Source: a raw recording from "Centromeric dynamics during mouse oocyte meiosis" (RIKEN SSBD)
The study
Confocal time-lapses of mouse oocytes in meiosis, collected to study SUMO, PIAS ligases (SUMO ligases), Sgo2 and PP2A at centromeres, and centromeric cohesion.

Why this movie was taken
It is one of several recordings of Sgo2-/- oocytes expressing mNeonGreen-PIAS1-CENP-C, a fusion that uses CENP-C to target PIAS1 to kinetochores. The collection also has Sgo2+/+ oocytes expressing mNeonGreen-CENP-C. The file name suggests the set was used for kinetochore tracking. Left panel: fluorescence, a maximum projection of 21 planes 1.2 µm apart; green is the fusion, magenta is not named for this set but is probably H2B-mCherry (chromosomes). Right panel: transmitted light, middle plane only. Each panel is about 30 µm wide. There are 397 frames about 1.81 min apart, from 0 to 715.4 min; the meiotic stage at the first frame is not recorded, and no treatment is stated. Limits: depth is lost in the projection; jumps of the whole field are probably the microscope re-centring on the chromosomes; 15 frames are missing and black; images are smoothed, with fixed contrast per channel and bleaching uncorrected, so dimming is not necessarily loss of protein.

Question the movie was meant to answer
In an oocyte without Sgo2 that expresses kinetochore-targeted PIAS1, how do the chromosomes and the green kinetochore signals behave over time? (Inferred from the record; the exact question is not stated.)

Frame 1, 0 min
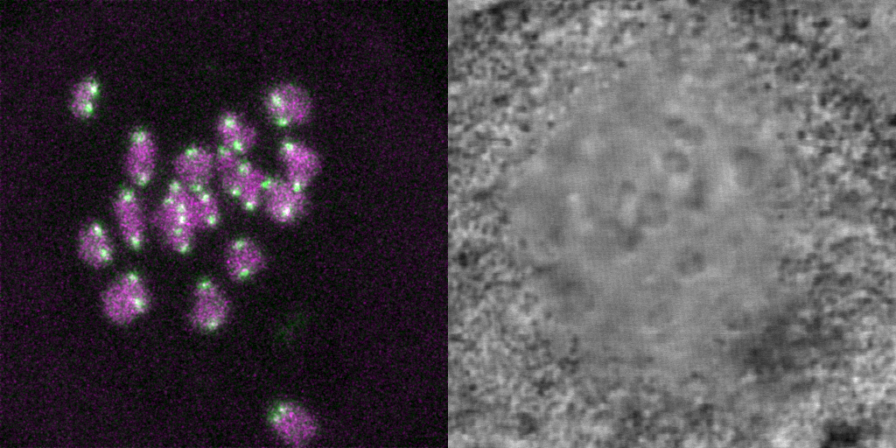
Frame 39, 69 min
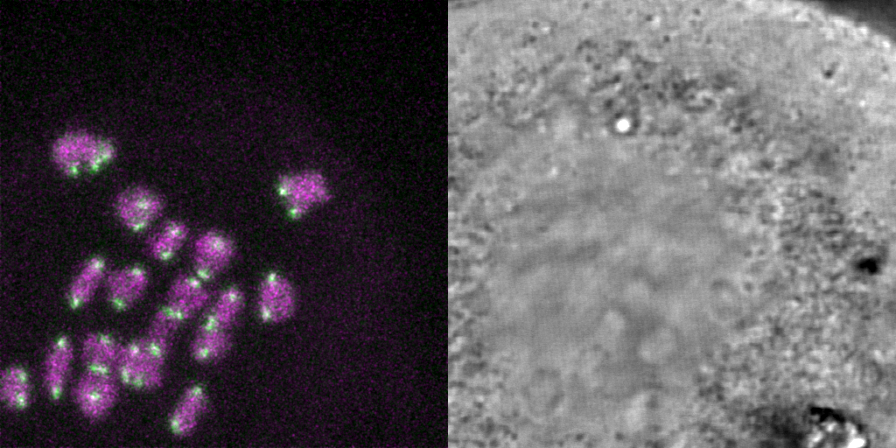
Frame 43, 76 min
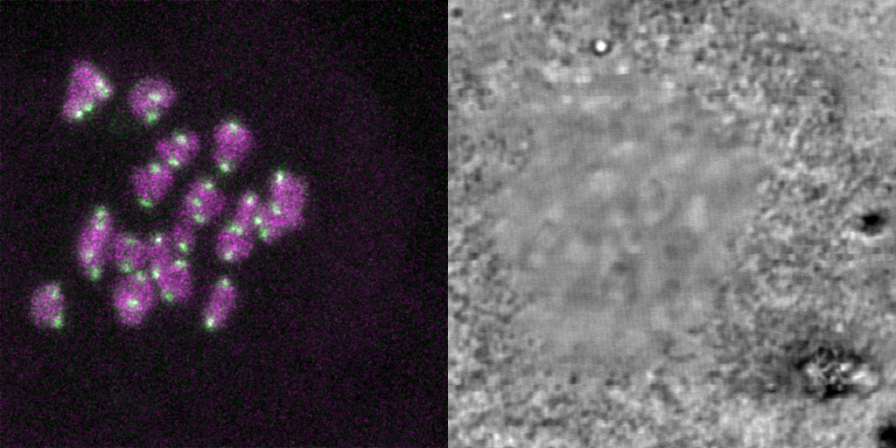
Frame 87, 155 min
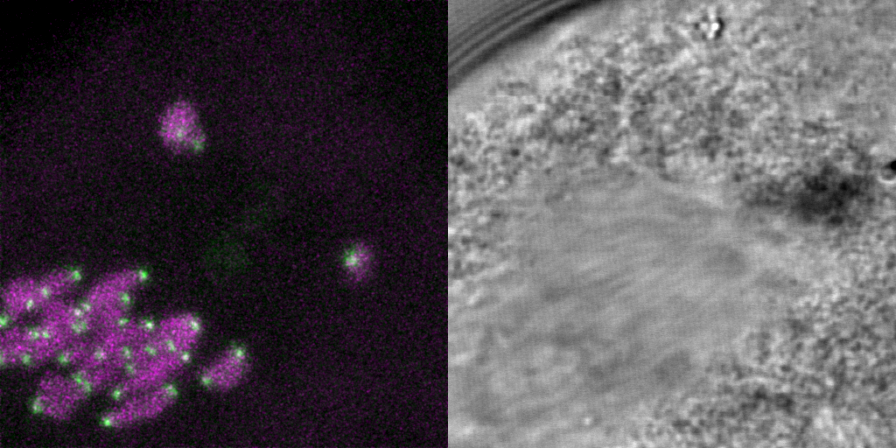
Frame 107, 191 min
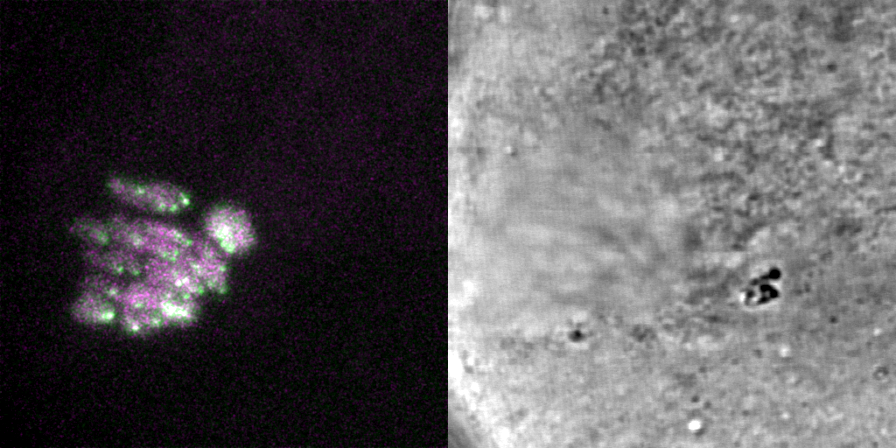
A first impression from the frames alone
A faint chromatin-free patch in the fusion channel persists beside the meiosis I spindle. Seen: a diffuse patch a few micrometres wide, in the mNeonGreen channel and without a chromatin counterpart, appears at 0, 20, 101, 143, 155 and 163 min. At first it lies near the dark granule cluster. By 143-163 min it sits in the granule-poor zone between the plate and the off-plate chromosome on the polar side. It appears to follow the spindle through its rotation. The notes do not mention it. Inference: it could be PIAS1-CENP-C gathered at a spindle pole or microtubule-organising centre, a PIAS1/SUMO-rich condensate, a nucleolar remnant, or autofluorescent organelles.

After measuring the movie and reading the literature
Faint kinetochore-probe patches near oocyte spindle poles
In five of six filmed mouse eggs, faint green clumps lie on opposite sides of the chromosomes, where the spindle ends should be, including one egg without the added PIAS1 enzyme; whether they are the fluorescent protein itself or natural glow was not tested.

What cannot be tested here comes first: there is no spindle-pole marker, no uninjected oocyte and no z-stack. The identity of the patches and the source of their light are therefore inferred.

The first reader saw a faint green patch without chromatin beside the meiosis I spindle. It is there. In 72 of 92 usable frames of the main movie (frames 1-100) there is at least one such patch, about 2.4 um2 in area. Its green excess is about a fifth of that on chromosomes and its red excess about 3% of chromosome red, so it is not an out-of-focus chromosome.

Its description needs two corrections. The patches lie on both sides of the plate in 36 of 85 frames, about 20 um apart; in 34 more only one side is detected. And they do not coincide with the dark granules. Of 103 patches beside an elongated plate, 95% lie within 30 degrees of its short axis, against 39% by chance, and they turn with it. They form clumps, doublets and arcs. This is where spindle poles should be, and would fit acentriolar MTOC material (PMC4501430, abstract). Maximum projection hides their depth, but does not explain this arrangement.

All three other PIAS1-CENP-C oocytes show them, with 86-95% of patches near the axis. The axis relation is looser in L1 when all early frames are used, and only the main movie rotates enough to test co-rotation.

The controls are two oocytes with Sgo2 that express mNeonGreen-CENP-C without PIAS1. One, with only three frames, has similar patches in all three, two on one side and one on the other, at 0.14-0.24 of chromatin green. The other, with 221 usable frames, shows none to the eye. Its chromatin green is about five times weaker, and injected blobs show that a proportionate patch would be missed; a looser detector gave 63 unchecked hits there. So in one oocyte neither PIAS1 nor loss of Sgo2 was needed, and a PIAS1-specific pole pool is not supported as the main cause. A contribution from PIAS1 is not excluded.

The simplest reading is that a small part of the CENP-C-based fusion gathers at the spindle poles (about 60%). Green autofluorescence there is the main rival (about 25%).

The probable source paper (Ding et al. 2018, from a reference) could not be read. The nearest opened paper reports CENP-V-GFP at MTOCs and poles in live mouse oocytes (PMC8586017); a limited search found no such report for CENP-C. The value is mainly a caution: a 'kinetochore-targeted' construct may not be confined to kinetochores. Imaging uninjected oocytes and staining pericentrin would decide it.

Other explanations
1. Pole-associated autofluorescence or other fusion-independent green material (about 25%). For: no uninjected oocyte, and near-background signal. Against, weakly: little red, no match with transmitted-light granules, none visible in Fig3C_1_L7, where display scale differs.
2. PIAS1- or SUMO-specific recruitment as the main cause (about 8%; a contribution is not excluded). For: SUMO-1 on meiotic spindles, as cited in PMC4616058. Against: similar patches with mNeonGreen-CENP-C alone in one oocyte. A proper comparison needs matched expression and genotype.
3. Nucleolar remnant or free condensate (about 4%). Does not predict positions on both sides of the plate that turn with it.
4. Out-of-focus or detached chromosome (about 2%). Red is 3-6% of chromatin red while green is 17-26%.
5. Noise, compression or display scaling (about 1%). Persists over many frames and in 5 of 6 oocytes.
Projection: a maximum projection may overlay material from any of 21 planes and shortens distances, so depth and true contact with the spindle are unknown. It does not explain patches on both sides that follow the plate axis. Excluding dilated chromatin favours the short axis; the random positions were drawn with the same exclusion and distance to allow for this.

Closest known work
Nearest opened: PMC8586017 (passages): CENP-V-GFP in live mouse oocytes lies on chromosomes, at gamma-tubulin MTOCs and on the spindle with pole enrichment. Same: a tagged centromere protein at MTOCs and poles in live meiosis I. Left as new: the same kind of pattern with a CENP-C-based fusion, unrelated to CENP-V, and still without a pole marker.
- PMC4616058 (opened, passages): SENP3 closely associated with gamma-tubulin in mouse oocytes; cites SUMO-1 on meiotic spindles and SUMO-2/3 at centromeres. Differs: no PIAS1 or CENP-C fusion.
- PMC4501430 (abstract only): MTOC fragmentation into ribbons and merging into two poles; would fit arcs and clumps.
- PMC10987117 (abstract only): RNF20 at both centromeres and spindle poles in oocytes.
- PMC11496499, PMC9194678, PMC12436617, opened: passages read report no CENP-C or PIAS1 at poles.
- PMC3322456 (Wang 2010, SUMO pathway in mouse oocytes): not available.

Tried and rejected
- One-sided patch linked to dark granules: rejected.
- 'PIAS1-specific because the control is negative': the first detector found 0 patches in 221 control frames but missed every injected blob of 3-8 units (0 of 26) and found 11 of 26 at 20 units, so that negative was discarded. The second control then showed patches.
- Whole-annulus maximum does not separate movies at its 2.5-unit cut: 96% of Fig3C_1_L7 frames pass it, and the main movie's weakest frames (10th percentile 3.6) overlap that control (3.0-5.0), though medians differ (8.9 against 4.1).
- A looser detector flagged 63 of 221 frames in Fig3C_1_L7. I saw no pole patches in the averaged images and did not check these hits; they are neither counted nor ruled out.
- Axis-following in L7, L1 and L6 is weak evidence: the shuffled score is already 0.65-0.82 against 0.67-0.88 observed. Only the main movie gives a strong rotation test.
- Frame windows for L7, L1 and L6 were set after viewing.
- Not tested: z position, uninjected oocytes, pole marker, meiosis II.

